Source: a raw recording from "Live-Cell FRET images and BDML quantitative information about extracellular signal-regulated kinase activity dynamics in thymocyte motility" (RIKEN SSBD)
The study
The authors use two-photon time-lapse imaging of T-lineage cells from Lck-EKAREV-NLS mice, which carry a nuclear FRET biosensor for ERK, in a lymph node, an explanted thymic lobe and thymic slices. Some sorted thymocytes were pretreated with the MEK inhibitor U0126 before being seeded onto slices.

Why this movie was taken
It is one of several untreated controls for comparison with U0126-pretreated cells, which were filmed on other dates. Sorted CD4 single-positive thymocytes were seeded onto a living slice of unlabelled C57BL/6 thymus. The region is medulla according to the paper, cortex in the archive title. Green is CFP + FRET, magenta red-channel autofluorescence, blue probably collagen second harmonic (channels inferred). Labelled cells are few, smooth green discs about 5-7 µm across, sometimes dim. Most signal is thought to be host autofluorescence: white or magenta bodies (dendritic cells according to the paper) and green specks or clusters. Colour and brightness do not report ERK activity. Each frame projects 11 planes 3 µm apart, so cells can enter or leave in depth; drift is uncorrected. 33 frames, 30 s apart, 16 min, starting 22.6 min into acquisition; field 254 µm.

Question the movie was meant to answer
How, if at all, do CD4 single-positive thymocytes move within the slice without MEK inhibition?

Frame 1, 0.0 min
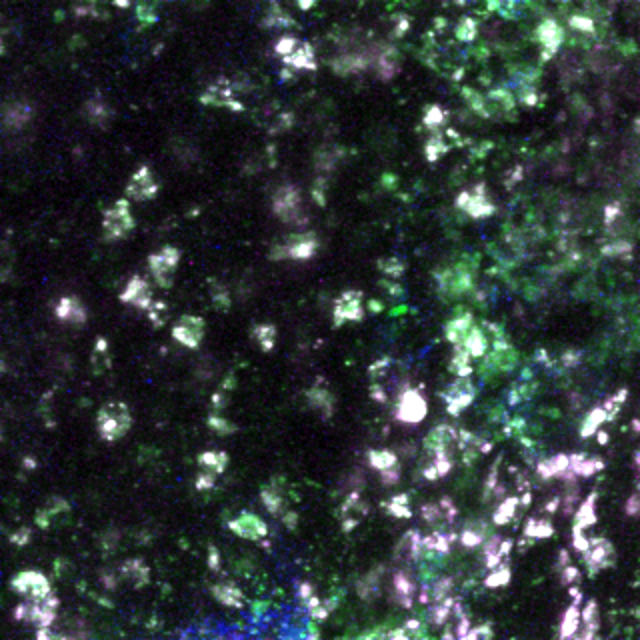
This living thymus slice holds a few sorted CD4 single-positive thymocytes among a much larger, unlabelled host population. In other work, such cells crawl quickly through the medulla, guided by CCR7 ligands and pushed by actin flow, scanning dendritic and epithelial cells for self-peptide on MHC class II. Strong TCR recognition can slow or arrest them, and it also activates ERK. The dataset asks whether ERK activity in turn shapes motility. These cells received no MEK inhibitor, so their movement is the baseline.

The nuclear biosensor marks thymocytes by their nuclei, which nearly fill such small cells. The one secure nucleus lies near the centre of the field, drawn out to about 8 by 4 µm and with almost no red-channel signal. It may be deforming as its cell squeezes through tissue, but one frame cannot show movement. The paler round body beside it carries strong red-channel autofluorescence, so it is probably part of a host cell. Another rounded body higher up carries less, but enough to make it doubtful as a thymocyte.

The larger granular bodies are host cells, probably dendritic cells or macrophages whose lysosomes hold autofluorescent material. They crowd one side of the tissue, while probable collagen at the lower edge suggests a septum, capsule or vessel wall. Whether this is medulla or cortex remains unsettled.

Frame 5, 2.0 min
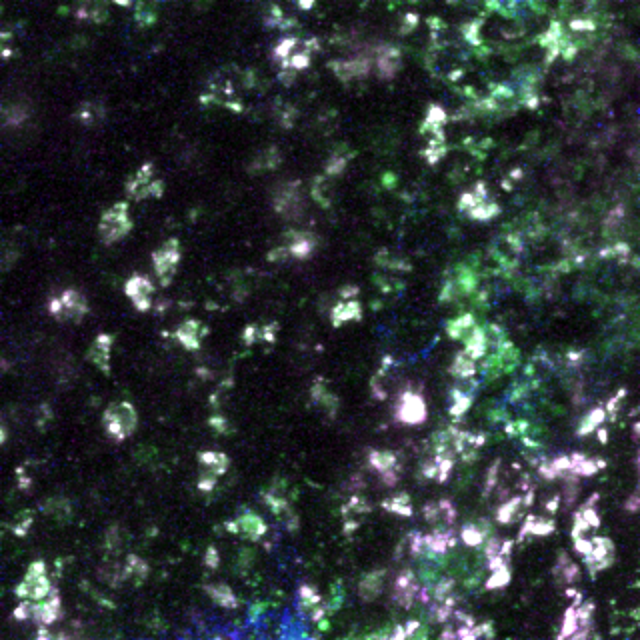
At least two CD4 single-positive thymocytes are crawling. The elongated nucleus near the centre reaches its paler neighbour by 0.5 min and lies just beyond it, toward the granular host cell, at 1.5 min, a net 14 µm at roughly 9-10 µm/min. Reviewed work gives 6-8 µm/min before positive selection and 12-16 µm/min after it [PMC4528182]. Its nucleus also rounds up, supporting deformation during crawling, probably driven by actomyosin. A dim nucleus about 5 µm further along at 2.0 min is probably the same cell, partly out of depth. The pale neighbour barely moves before fading, as expected of a host body.

A second thymocyte enters at the edge of the sparse tissue at 0.5 min, creeps 6 µm to a large granular host cell by 1.5 min, and at 2.0 min only a sliver of its nucleus shows in the cleft between that cell and the next. It appears to be squeezing between two phagocytes.

The rounded body above the central crawler stays put throughout. It could be a held thymocyte, but its red-channel autofluorescence makes a host body more likely. A smooth nucleus is also distinct beside the probable collagen from 1.5 min.

Host cells mostly hold position, so tissue drift does not explain either crawler's path.

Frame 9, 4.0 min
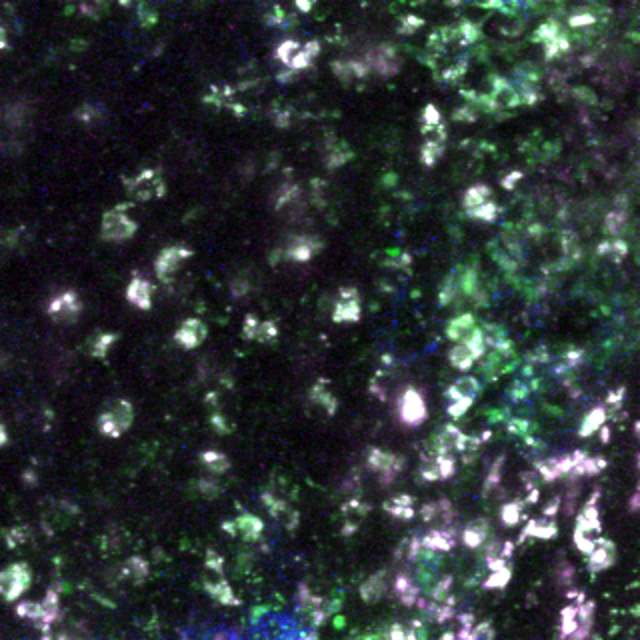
Both crawling CD4 single-positive thymocytes keep moving. The central one can be followed through a dim stretch: after little shift at first, it passes the granular host cell, bends, and is bright and flattened by 4.0 min, about 18 µm of path in 2 min (9 µm/min). The dimming without loss suggests that it dipped in depth rather than left.

The second thymocyte emerges from the cleft between the two granular host cells and is clear of them by 3.5 min, having covered about 16 µm in 1.5 min, before it slows. The larger of the two host cells pulls away by about 7 µm, mostly between 2.5 and 3.5 min. The thymocyte may have taken advantage of the opening gap, but the frames do not show which cell caused it. Passage so close to phagocytes would allow scanning of their peptide-MHC, though contact signalling is not reported here.

The nucleus beside the probable collagen shifts about 5-6 µm along the tissue border in 2 min (3 µm/min), while its neighbours do not. The cell may be gripping matrix or stroma there.

The rounded, autofluorescent body near the centre remains in place and dims. Other host cells extend and retract short processes, which supports a living slice.

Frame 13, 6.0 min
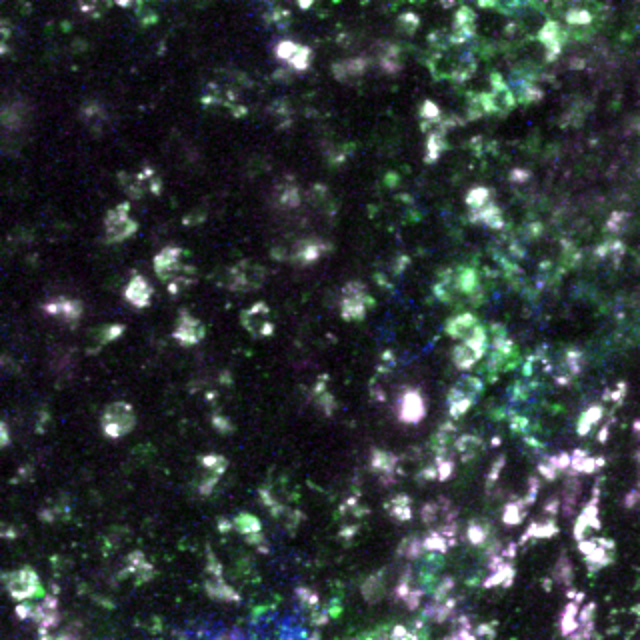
One uninhibited CD4 single-positive thymocyte runs fast while another pauses and turns back. From 4.0 to 5.5 min the central cell, on the track it has followed since the start, travels about 18 µm of path (roughly 12 µm/min): slowly at first, then about 9 µm between 4.5 and 5.0 min, before turning and continuing for 5-6 µm. Its nucleus changes from flattened to compact, as expected if actomyosin pushes it through crowded tissue. It is not securely found at 6.0 min, so the cell has probably left the imaged depth.

The thymocyte that had passed between two granular host cells lingers just beyond them from 4.0 to 5.0 min, shifting only 2-3 µm per half minute. It then reverses, moving back about 11 µm by 6.0 min to lie against the larger host cell, which has itself moved back toward its neighbour. Pausing and returning fit repeated scanning of one antigen-presenting cell, but a local dead end in the tissue could do the same.

The nucleus beside the probable collagen pauses, then shifts about 3-4 µm between 5.0 and 5.5 min, so its movement is intermittent. The rounded autofluorescent body near the centre stays put without dimming further, which argues against progressive bleaching there.

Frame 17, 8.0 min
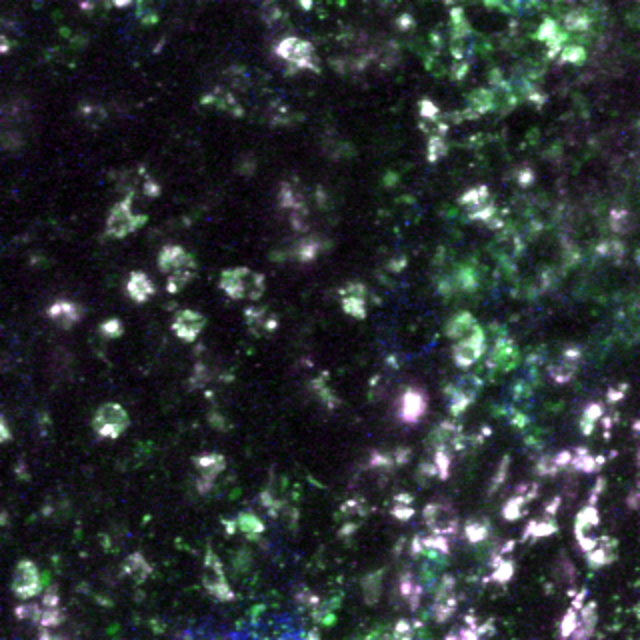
A CD4 single-positive thymocyte again works along the large granular host cell at the edge of the sparse tissue. The nucleus lying against it at 6.0 min is not distinct at 6.5 and 7.0 min. One then shows at the host cell's far rim at 7.5 min and slides about 7 µm around it by 8.0 min. It could be the same cell, hidden behind the host cell in between, or a new one. Staying in contact while moving would suit scanning of peptide-MHC, but overlap in depth could look the same. Another nucleus shows briefly at the lower tissue edge at 7.0 min, and a further one has come into view there by 8.0 min.

The small body against a granular host cell near the centre, clear at 6.5-7.0 min and gone by 7.5 min, has stood there since the start and carries strong red-channel autofluorescence. It is therefore probably a host granule, and its loss is no evidence of a thymocyte moving on. The rounded autofluorescent body stays in place. The nucleus beside the probable collagen holds, then shifts about 4 µm after 7.5 min.

One host cell near the centre becomes much brighter by 7.5 min, probably rising into the imaged depth, while a tailed cell retracts into a compact body.

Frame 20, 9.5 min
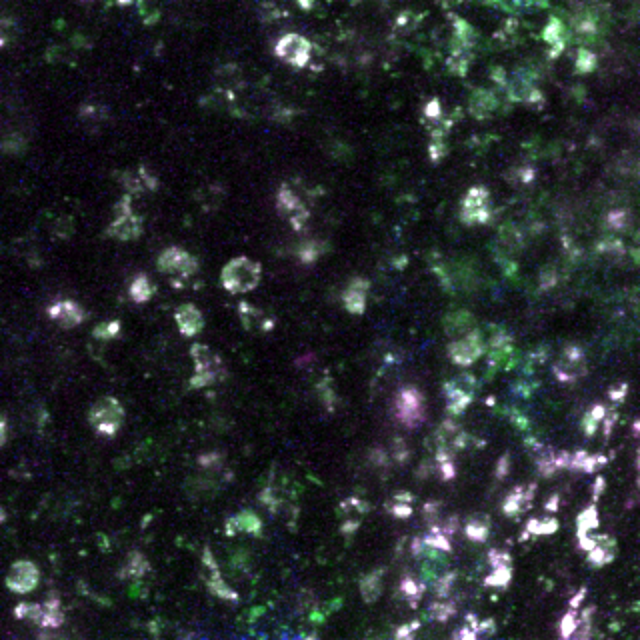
A CD4 single-positive thymocyte makes the clearest fast run of this interval. The nucleus that came into view at the lower tissue edge at 8.0 min travels about 19 µm by 9.5 min (nearly 13 µm/min), curving to reach a granular host cell. Its steps are even, 6-7 µm each half minute, so this is sustained crawling. Meanwhile the nucleus sliding around the larger host cell slows to 4 µm, then less than 2 µm, and fades by 9.0 min. The one beside the probable collagen barely moves until 9.0 min, then shifts roughly 4 µm.

The rounded autofluorescent body near the centre fades at its old site. Many other fixed bodies fade with it, and signal across the whole field drops by about a fifth between 8.0 and 9.5 min, so a shift of the tissue in depth explains this better than release from arrest.

Host material also moves: a compact autofluorescent body, smaller than a thymocyte nucleus, leaves the side of a granular cell and covers about 12 µm in 1.5 min (8 µm/min). It could be a lysosome-rich granule carried by a small motile cell or a phagocyte's process. Speed alone therefore does not identify a thymocyte. The host cell that brightened by 7.5 min stays in view and rounds up into a ring-like body.

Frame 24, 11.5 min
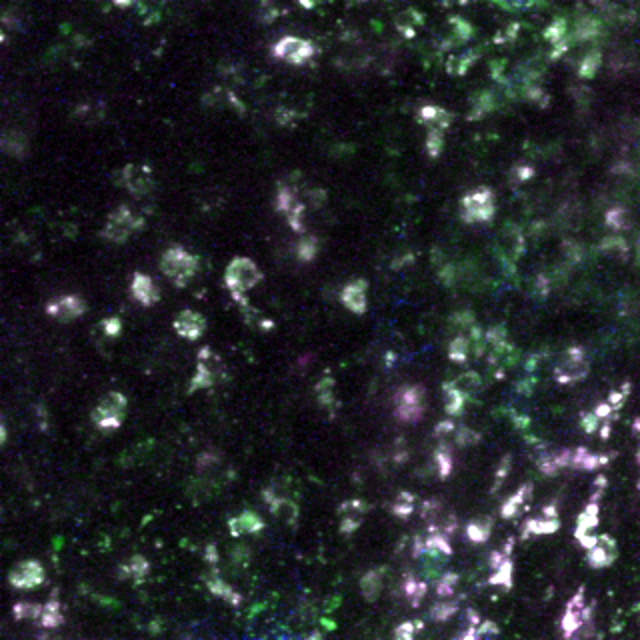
Several CD4 single-positive thymocytes crawl at once. In the sparse tissue, the nucleus that reached a granular host cell moves along its side and away, about 16 µm of path in 2 min (8 µm/min), with a slow step between 10.0 and 10.5 min and a turn back toward the lower tissue edge. At 11.5 min it overlaps a thin autofluorescent strand that was there from the start, so the drawn-out shape there is not good evidence of squeezing. A second nucleus, visible from 11.0 min, moves about 4-5 µm toward the larger granular host cell at the tissue edge. Both are in view together at 11.0 and 11.5 min, so they are separate cells.

At the upper tissue edge, a third nucleus appears at 10.5 min and covers about 15 µm by 11.5 min (15 µm/min), a fast run across three positions. The nucleus beside the probable collagen creeps, with one larger step of 3-4 µm between 10.5 and 11.0 min, so its stop-and-go behaviour continues.

Meanwhile, a ring-like host cell near the centre draws out toward its granular neighbour by 11.0 min. This may be a phagocyte's process making contact, but overlap in depth could look similar.

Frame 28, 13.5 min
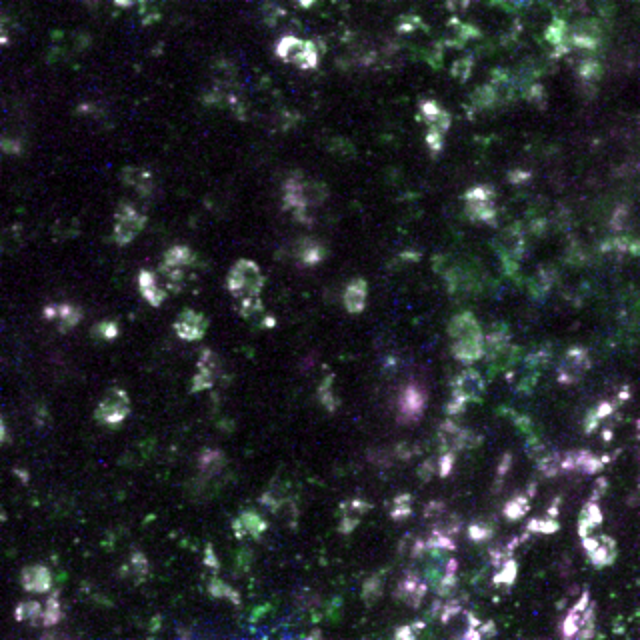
Two CD4 single-positive thymocytes keep crawling in the sparse tissue, in different ways. The one that turned near the granular host cell runs back toward the lower tissue edge, about 13 µm between 11.5 and 12.5 min (13 µm/min), dimming as it goes, and is lost by 13.0 min. Its path has looped almost back to where it entered. The elongated signal it passed is a fixed host strand, not a paused nucleus.

The second thymocyte moves about 7-8 µm to the larger granular host cell by 12.0 min, then skirts its rim and rests at its side at 13.0-13.5 min, roughly 20 µm of path in 2 min. Moving while staying close to a phagocyte fits scanning of its peptide-MHC, though overlap in depth is not excluded. At the upper edge, the fast runner fades by 12.5 min. Beside the probable collagen, the nucleus shifts about 3 µm early, then hardly moves and dims.

The large granular body of about 14 by 20 µm, clear again from 12.0 min, has been in place since the start. It probably consists of two touching host cells coming back into depth. Near the centre, the ring-like cell's thin extension thickens and shortens, fitting a retracting process, while two granular neighbours close their gap.

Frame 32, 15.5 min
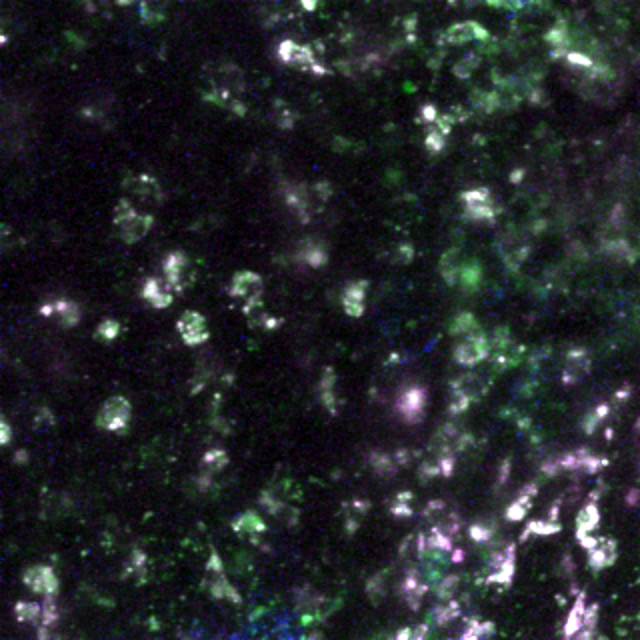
An uninhibited CD4 single-positive thymocyte probably makes a short, fast run and then pauses. A smooth nucleus about 5 µm wide, faint at 14.0 min and clear at 14.5 min, lies near the upper granular host cells. It is about 11 µm away at 15.0 min and has hardly moved by 15.5 min, while the nearest host cell holds position. If this is one cell, the step is about 22 µm/min, quick even beside the 12-16 µm/min reported after positive selection [PMC4528182], so a second cell rising into depth remains possible. Beside the probable collagen, a dim nucleus shifts roughly 9 µm along the border between 13.5 and 14.5 min, then a small bright one stays put where that path ends from 15.0 min. This is probably the same cell making another stop-and-go step, though its dimness weakens the link.

The thymocyte resting at the larger granular host cell is no longer distinct from 14.0 min.

Other host cells reshape in place. The ring-like cell at the upper border pushes out a short process, while a granular strand linking two bright cells thins after 14.0 min, probably as a process retracts. Such probing continues while most cell bodies stay anchored.

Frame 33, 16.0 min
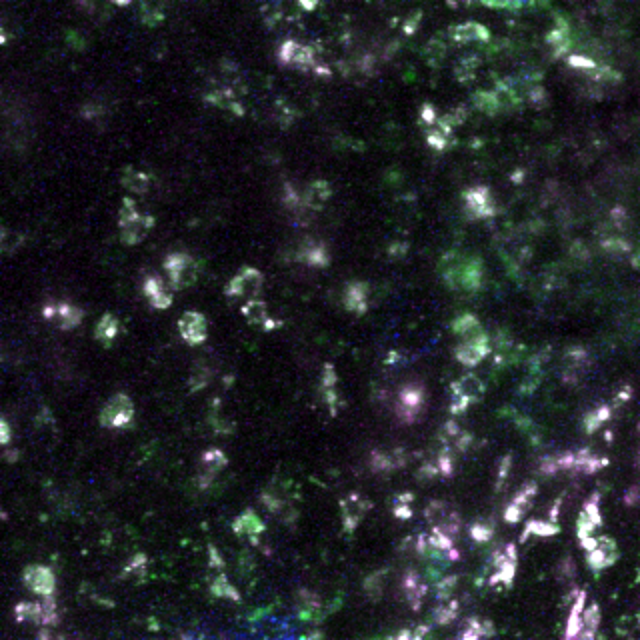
A CD4 single-positive thymocyte near the upper granular host cells probably ends its pause. Its smooth nucleus shifts about 5 µm in 30 s (10 µm/min) and dims while the nearest host cells hold position, which fits renewed crawling, perhaps with a move toward the edge of the imaged depth. The candidate beside the probable collagen dims and shifts only about 2 µm, so it remains essentially held.

Among host cells, one granular body again shows a clear ring of granules around a dark centre about 8 µm across, possibly its nucleus or an engulfed body, though a small depth change would sharpen it too. The elongated cells near the tissue edge stay anchored. The rounded autofluorescent body near the centre is faintly visible again at its old site, as expected if the tissue shifted in depth and partly returned.

Over 16 min, CD4 single-positive cells without MEK inhibition crawl at path speeds of about 9-11 µm/min on the longer tracks, with faster steps, short pauses, turns and returns to the same host cells. One beside the probable collagen mostly stays confined. The few tracks, cut short by travel in depth, do not show what ERK contributes.

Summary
CD4 single-positive thymocytes normally crawl by actin flow and adhesion, pausing to scan antigen-presenting cells; recognising self-peptide can arrest them and activate ERK. In this slice, most secure thymocytes crawl. One near the centre can be followed from 0 to 5.5 min over about 55 µm of path, its nucleus changing shape as it ran at up to 12 µm/min. Another entered at 0.5 min, squeezed between two granular host cells, paused beyond them, and came back to the larger one by 6.0 min. A third entered at 8.0 min, reached a granular host cell at 9.5 min, turned and looped back by 12.5 min. A fourth moved to the larger host cell and around its rim from 11.0 to 13.5 min. A nucleus beside the probable collagen crept in small steps. Granular host cells, probably dendritic cells or macrophages, mostly held position while reshaping, so tissue drift does not explain the runs. A rounded body that stayed put from 0 to 8 min carries red-channel autofluorescence the crawlers lack, so it is probably of host origin.

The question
The movie answers in part. Without MEK inhibition, CD4 single-positive thymocytes crawl at about 9-11 µm/min along the longer tracks, with steps up to about 15-18 µm/min, brief pauses and frequent turns. Two tracks ended only 7-14 µm from where they began after about 50 µm of path, so these cells searched locally rather than moving straight. The apparent 22 µm/min step between 14.5 and 15.0 min could be two cells. One confined cell shows that not every thymocyte runs, but there is no secure case of complete arrest. Tracks are few and cut short by travel in depth, so population speed and arrested fraction remain unknown. ERK's role cannot be judged from this control alone.

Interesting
1. Thymocytes kept visiting the same large granular host cell: one passed it by 2.5 min and lay against it at 6.0 min, and nuclei moved around its rim at 7.5-8.5 and 12.0-13.5 min. Antigen scanning, chemokine from that cell, or a narrow path through the tissue could explain this. Confidence is high for proximity, low for cause. Calcium reporters, MHC class II or CCR7 blockade and per-cell ERK FRET ratios could separate these.

2. The large, bright host cell below the centre dims gradually and then sharply from 8.0 to 9.5 min, when signal falls by about a fifth across the field, and by 16.0 min shows a compact bright core within a fainter halo, barely moving. A shift in depth probably explains much of it, though granules may also be gathering, or the cell dying or bleaching. Confidence is high for the change, moderate for depth. Full z-stacks with lysosome and death markers would help.

3. A ring-like host cell, distinct from 7.5 min, draws toward its granular neighbour by 11.0 min and lies against it at 13.5 and 16.0 min. This could be phagocyte contact or material exchange, or overlap in depth. Confidence is low to moderate. Membrane reporters in CD11c- or macrophage-lineage cells, imaged in three dimensions, could test it.

